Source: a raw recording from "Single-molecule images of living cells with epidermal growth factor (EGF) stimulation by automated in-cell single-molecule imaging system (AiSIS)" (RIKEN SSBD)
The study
An automated microscope finds, focuses and films living CHO-K1 (Chinese hamster ovary) cells in a 96-well plate, while a robot adds EGF or mock solution. In the group's paper the cells were serum-starved and expressed human EGF receptor tagged with GFP.

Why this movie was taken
It is one of a series with one short movie per inner well, imaged in sequence on one day; 33 of 60 wells are available. There is no plate map, so this well's treatment (EGF dose or mock) and the time since addition are unknown; no addition is recorded during the movie. Grey: EGFR-GFP in the basal membrane, by TIRF with 488 nm light. A spot can be one receptor, a cluster or unresolved neighbours. 100 consecutive frames, 33 ms apart (3.3 s); field 37 µm across, 0.072 µm per pixel. Scaled to 8 bits (brightest spots may be clipped), lightly smoothed, fixed contrast; no time binning or photobleaching correction. Brightness cannot be compared between movies.

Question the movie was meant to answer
How are EGFR-GFP spots distributed on the basal membrane, and how do their positions, number and brightness behave over 3.3 s?

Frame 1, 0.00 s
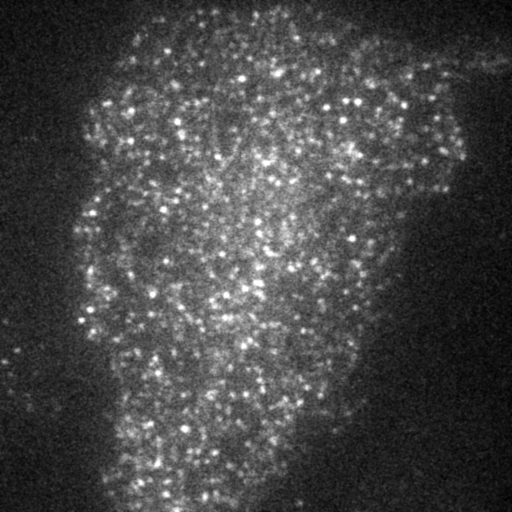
A CHO-K1 cell lies spread on the glass, and its basal membrane carries human EGFR-GFP as several hundred spots, at a density where many neighbours overlap. EGFR is a single-pass receptor tyrosine kinase. From other work, it diffuses in the membrane as monomers and some preformed dimers; EGF promotes dimers and larger clusters, the kinases phosphorylate the partners' tails, adaptors such as Grb2 bind, and receptors slow and enter clathrin-coated pits. The movie probes the motion, number and brightness of these spots over 3.3 s, long enough for diffusion and bleaching, but short for most endocytic events.

At this moment the receptors occupy the whole footprint, out to the lobed margins, with no single polar patch. Spot brightness varies widely: many dim spots lie among fewer bright ones, which probably hold several receptors or unresolved neighbours, though height above the glass also affects brightness. The haze beneath the cell centre could be fast or crowded receptors, or receptors in internal membranes just above the surface. Sparse spots beyond the left margin probably belong to a neighbouring cell or to membrane left on the glass. One frame cannot show mobility, and clusters occur in resting cells too, so nothing here reveals whether EGF is bound.

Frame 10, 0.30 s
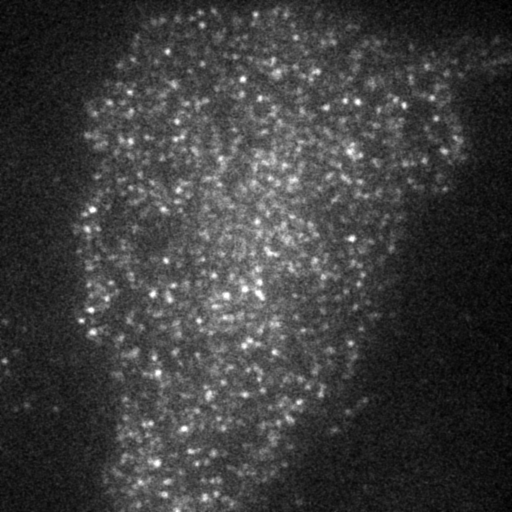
The receptors differ in mobility, and the brighter spots hold best. About 94% of the brightest tenth of EGFR-GFP spots still have a spot within 0.15 µm after 0.3 s, including several along the left margin and in a cluster below the cell centre, but only about a third of the dimmest do, fewer than noise alone would lose. From other work, EGFR-GFP in CHO cells diffuses at about 0.1 µm²/s (PMC6650801), or roughly 0.35 µm in this time. The steady spots are therefore probably confined, perhaps as clusters, in coated pits or by the cortical actin mesh. One bright spot midway down the left margin is less fixed and shifts about 0.2 µm along the margin.

The whole footprint also dims by about 15%, and some bright spots fade where they sit: one in the upper right of the cell weakens over several frames and is lost in its surroundings by 0.30 s. Fading in place across the cell fits loss of GFP light better than internalisation, which usually takes far longer. The cell outline is unchanged, and immobile spots occur with or without EGF.

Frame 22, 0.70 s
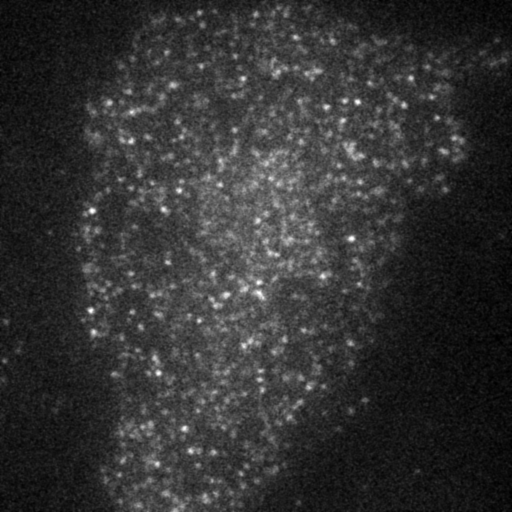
The receptor population keeps its range of mobilities, but fewer EGFR-GFP molecules now report: the cell has lost about 30% of its starting light. Several bright spots, including one midway down the left margin, one near the right side of the cell body and a pair in the upper right, stay within about 0.1 µm of their 0.30 s positions. They have now been held there for 0.4 s, which strengthens the case for confinement, while much of the dim population between them keeps rearranging.

One bright spot left of the cluster below the cell centre holds its place, weakens after 0.57 s and is only faint by 0.70 s. Loss without displacement could be GFP bleaching, a reversible GFP dark state, or release of a held receptor. In the upper right, the spot that had faded by 0.30 s partly regains its light at the same site by about 0.60 s, so at least some of these losses are blinking or are made good by another receptor. The central haze persists and a spot-poor zone to its left stays put, so this pattern probably reflects cell structure or membrane height. The margins do not move, and nothing here distinguishes EGF from mock.

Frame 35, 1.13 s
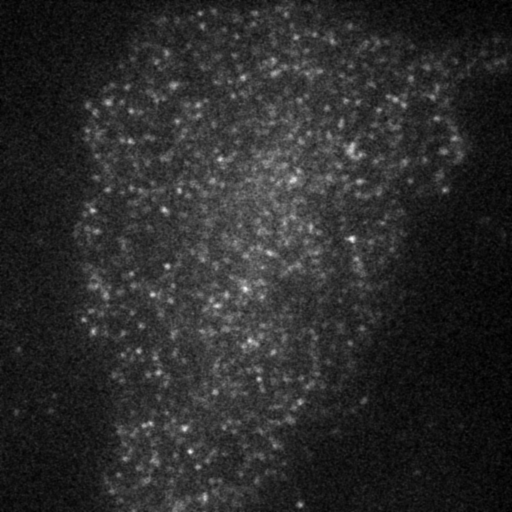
The EGFR-GFP population keeps losing fluorescence, but some held sites regain signal, which bleaching cannot explain. The bright spot left of the cluster below the cell centre, almost lost by 0.73 s, returns at the same place by about 0.83 s. Within the cluster, one member that had dipped by 0.70 s recovers by 0.77 s, while its right-hand neighbour fades from about 0.93 s and is gone by 1.03 s. Left of the upper centre, a faint held spot brightens at 0.97–1.07 s and drops back by 1.10 s. Reversible GFP dark states would return light to exactly the same site; a mobile receptor joining or passing over could also do so, and pairing is not shown.

Losses come at different times. The upper-right pair drops at about 0.7–0.85 s, and a lower left-margin spot lasts to about 0.90 s and is mostly gone by 1.00 s. The spot left of the central haze dims and flickers after 0.77 s but keeps its position, as expected if a held site carries several receptors. It and the one near the right side have now been held for over 1.1 s, the latter at almost constant brightness. The cell edge stays still, and EGF status remains undetermined.

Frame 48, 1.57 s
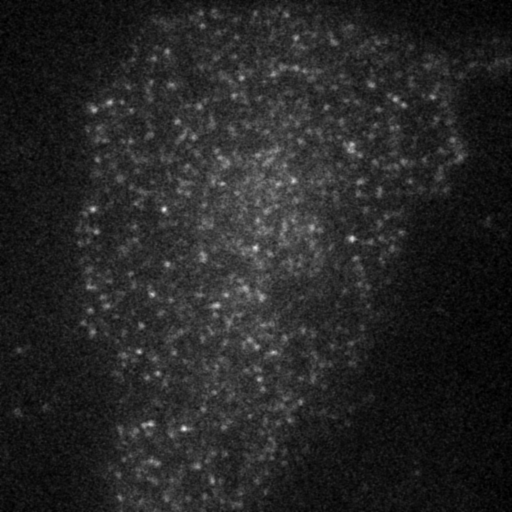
The confined EGFR-GFP sites now show gains and losses that are separate from the general fading. The spot left of the central haze and the one near the right side hold their places, now for over 1.5 s, so their restraint outlasts many steps of the mobile receptors. The first returns by about 1.27 s to the brightness it had before 0.77 s, so its earlier dip was not permanent bleaching; a GFP dark state or exchange of a receptor is more likely.

At the upper left margin, a held site is brighter by 1.27 s and still visible at 1.57 s, as if a receptor had joined and stayed. Inward and below it, another site brightens by 1.20 s, holds still, then falls sharply at 1.33 s. Within the lower haze, a spot emerges between 1.43 and 1.57 s. Capture and release of mobile receptors could explain these, but blinking or chance overlap remains possible.

A bright spot below the haze weakens unevenly in place after 1.33 s, probably because some of its GFPs bleach. About half the starting fluorescence is now gone, while the cell margins barely move.

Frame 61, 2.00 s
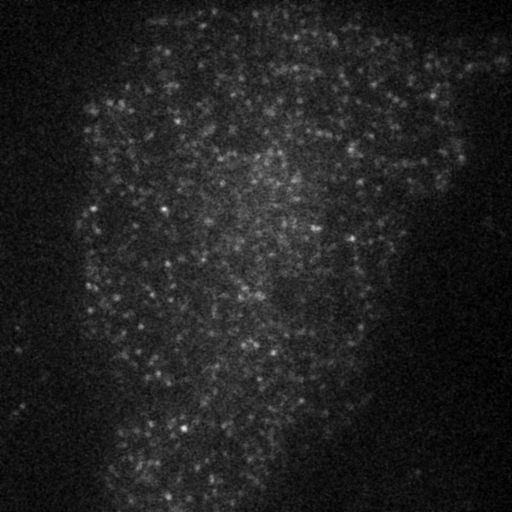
The held sites now lose light in steps while keeping their places. The EGFR-GFP spot near the right side, nearly constant for 1.6 s, falls by about a quarter between 1.67 and 1.70 s, and the spot left of the haze falls by a similar fraction at 1.80 s. Sudden partial loss without movement suggests that each site holds several receptors and that one or more GFPs bleached, though a receptor leaving could look the same. The spot that emerged in the lower haze fades after about 1.67 s and is gone by 1.80 s, so if it was a capture it lasted only a few tenths of a second. The gain at the upper left margin ends abruptly at 1.67 s, leaving a dim, broad patch.

The spot left of the haze becomes elongated around 1.80–1.93 s and briefly brightens at 1.97–2.00 s, probably as another receptor lingers at or beside it. At the haze's right side, an elongated signal is brighter by 1.87 s and persists; it resolves into two sites about 0.4 µm apart, too far for a dimer. The mid-left-margin spot shifts about 0.15 µm along the margin near 1.80 s, so it is less fixed than the other two. The footprint is unchanged.

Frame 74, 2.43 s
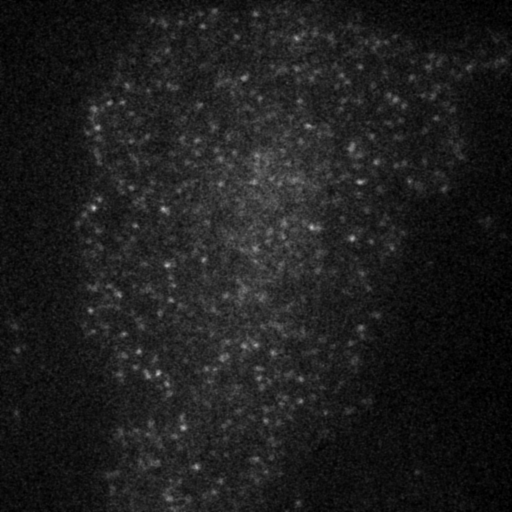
The confined EGFR-GFP sites persist, but their fluorescence falls in discrete steps. The bright spot in the lower lobe loses about half its light between 2.10 and 2.17 s and then holds a lower level at the same place. The spot near the right side drops by roughly a quarter between 2.23 and 2.27 s. Losing part of its light without moving suggests that each site held several GFPs and some bleached, although one receptor leaving a cluster could look the same. The spot left of the haze falls back after 2.00 s to its level of 1.80–1.93 s, so its rise just before was transient. The spot left of the upper centre leaves no such remnant and is lost by about 2.30 s.

Two held sites gain signal. The one below the haze brightens around 2.10–2.27 s and then weakens, whereas one in the right part of the cell is brighter by 2.30 s and remains so, perhaps after capturing a mobile receptor; blinking or overlap is still possible. The spot near the right side has now stayed within 0.1 µm for 2.4 s. The mid-left-margin spot has not: it sits about 0.2 µm from where it was at 1.00 s, so its confinement is looser. The footprint is unchanged.

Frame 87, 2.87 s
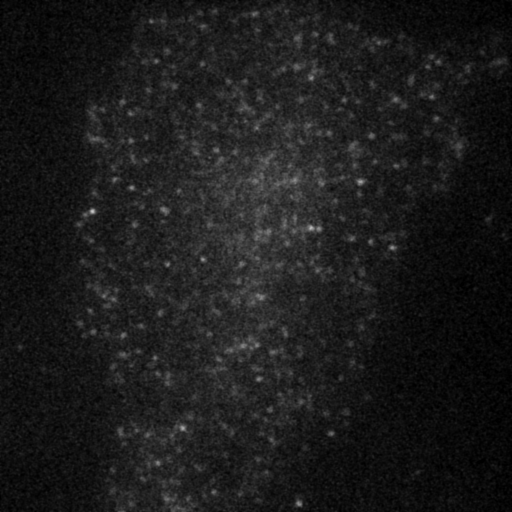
The confined EGFR-GFP sites keep losing signal, and the mid-left-margin spot further weakens the idea of fixed anchoring: it stays bright while shifting about 0.2 µm back along the margin, mainly after 2.57 s. Its holding structure may be moving, the receptor may be wandering in a small zone, or a close neighbour may now dominate the light.

The spot near the right side loses about half of its remaining light between 2.67 and 2.83 s without moving. Below the spot left of the haze, another site fades over about 0.2 s after 2.53 s to a faint signal. A pair near the lower left margin largely disappears by 2.57 s. Such losses in place fit bleaching, though blinking or release is possible. A site toward the right edge instead strengthens by about 2.67 s and persists, as does an isolated spot just outside the lower lobe, perhaps after a receptor arrived or through GFP recovery.

The two sites at the haze's right side move slightly apart, from roughly 0.45 to 0.6 µm. These are neighbouring sites, too far apart to be one dimer, and they need not share one anchor. The footprint holds, and EGF status remains unknown.

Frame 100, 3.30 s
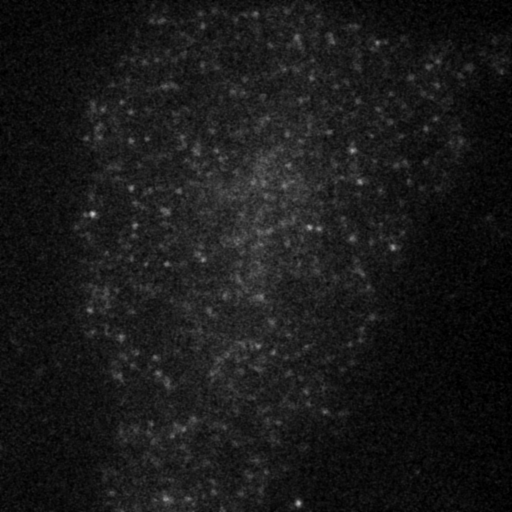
The mid-left-margin EGFR-GFP spot moves about another 0.2 µm along the margin, mostly after 3.07 s, while the held sites near the right side and at the haze's right edge stay within about 0.1 µm. Stage drift therefore cannot explain its shift; the receptor probably wanders within a small zone or rides a moving membrane structure, although a brightening neighbour is possible.

Elsewhere, a bright spot in the lower lobe falls to a faint trace by about 3.03 s, consistent with bleaching, while the spot left of the haze keeps its place and its reduced light. Other sites gain. The isolated spot just outside the lower lobe roughly doubles by 2.93 s. The site below the spot left of the haze, faint at 2.83 s, is brighter again from 2.87 s, and a diffuse patch in the right part of the cell gains a compact spot by about 3.13 s that persists. Receptor arrival or GFP recovery could explain these.

By the end, about a third of the initial fluorescence remains across an unchanged footprint. Some receptors stay confined for seconds amid a mobile, crowded pool. The movie shows neither internalisation nor EGF status.

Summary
EGFR is a membrane-spanning receptor kinase; from other work, it diffuses as monomers and dimers, slows in clusters, and signals when EGF stabilises active dimers. In this CHO-K1 cell, several hundred EGFR-GFP spots occupy the whole footprint at 0.00 s, over a central haze. Mobility is graded with brightness: after 0.3 s about 94% of the brightest tenth of spots still have a spot in place, but only about a third of the dimmest. Sites near the right side and left of the haze stay within about 0.1 µm throughout, longer than the roughly 1 s immobile periods of tracked EGFR in EGF-treated MCF-7 cells (PMC4648588), and are probably confined by coated pits, cortical actin or clustering. Several lose light in steps without moving (right side at 1.70, 2.27 and 2.67–2.83 s; lower lobe at 2.10–2.17 s), as expected when some of several GFPs bleach, although release is possible. Other losses reverse in place (left of the lower cluster, faint at 0.70 s and back by 0.83 s), so blinking or receptor exchange also contributes. Some sites brighten, briefly (lower haze, 1.57–1.80 s) or persistently (haze's right edge, from 1.87 s), through receptor arrival, GFP recovery or overlap. By 3.30 s about a third of the light remains, yet the footprint is unchanged. That favours bleaching over receptor loss from the surface.

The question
The movie answers it partly. Distribution is clear: receptors cover the basal membrane and margins with uneven brightness and a spot-poor zone left of the haze (0.00 s, 0.70 s). Position is clear mainly for bright sites: several persist from 0.00 to 3.30 s, while dim receptors are too crowded for reliable tracks, so no diffusion coefficient is given. Visible number and brightness fall throughout: light above background halves by about 1.55 s, to a similar degree in the haze and at the margins, and spots above one fixed brightness drop from about 440 to 80, mostly by probable bleaching, with local gains. Stoichiometry, dimerisation, internalisation and EGF response cannot be determined, since treatment and timing are unknown.

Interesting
1. The mid-left-margin spot is not anchored. It shifts about 0.2 µm along the margin by 0.30 s, lies about 0.35 µm from its start by 2.43 s, then reverses by about 0.45 µm by 3.30 s, ending near its start while other sites hold. A receptor may be exploring a small edge compartment, or neighbours may take turns dominating. Confidence in the motion is fairly high, in the cause low. Track it alongside labelled actin and clathrin.

2. Some held sites dim and then regain light at the same place: left of the lower cluster (0.70–0.83 s), in that cluster (0.70–0.77 s) and left of the haze (0.77–1.27 s). GFP dark states, or one receptor replacing another at a persistent trap, could explain it. The reversals are clear, their cause uncertain. A second, non-blinking label would separate the two.

3. An isolated spot just outside the lower lobe switches repeatedly: visible at 0.00 s, dark near 0.55 s, back at 1.00–1.20 s, dark at 1.40–2.20 s, then brightest of all from 2.93 s, always within about 0.2 µm. That pattern suits GFP blinking, with perhaps a second receptor arriving later along membrane left on the glass. The switching is clear, its cause uncertain. Compare fixed cells and a non-blinking label.

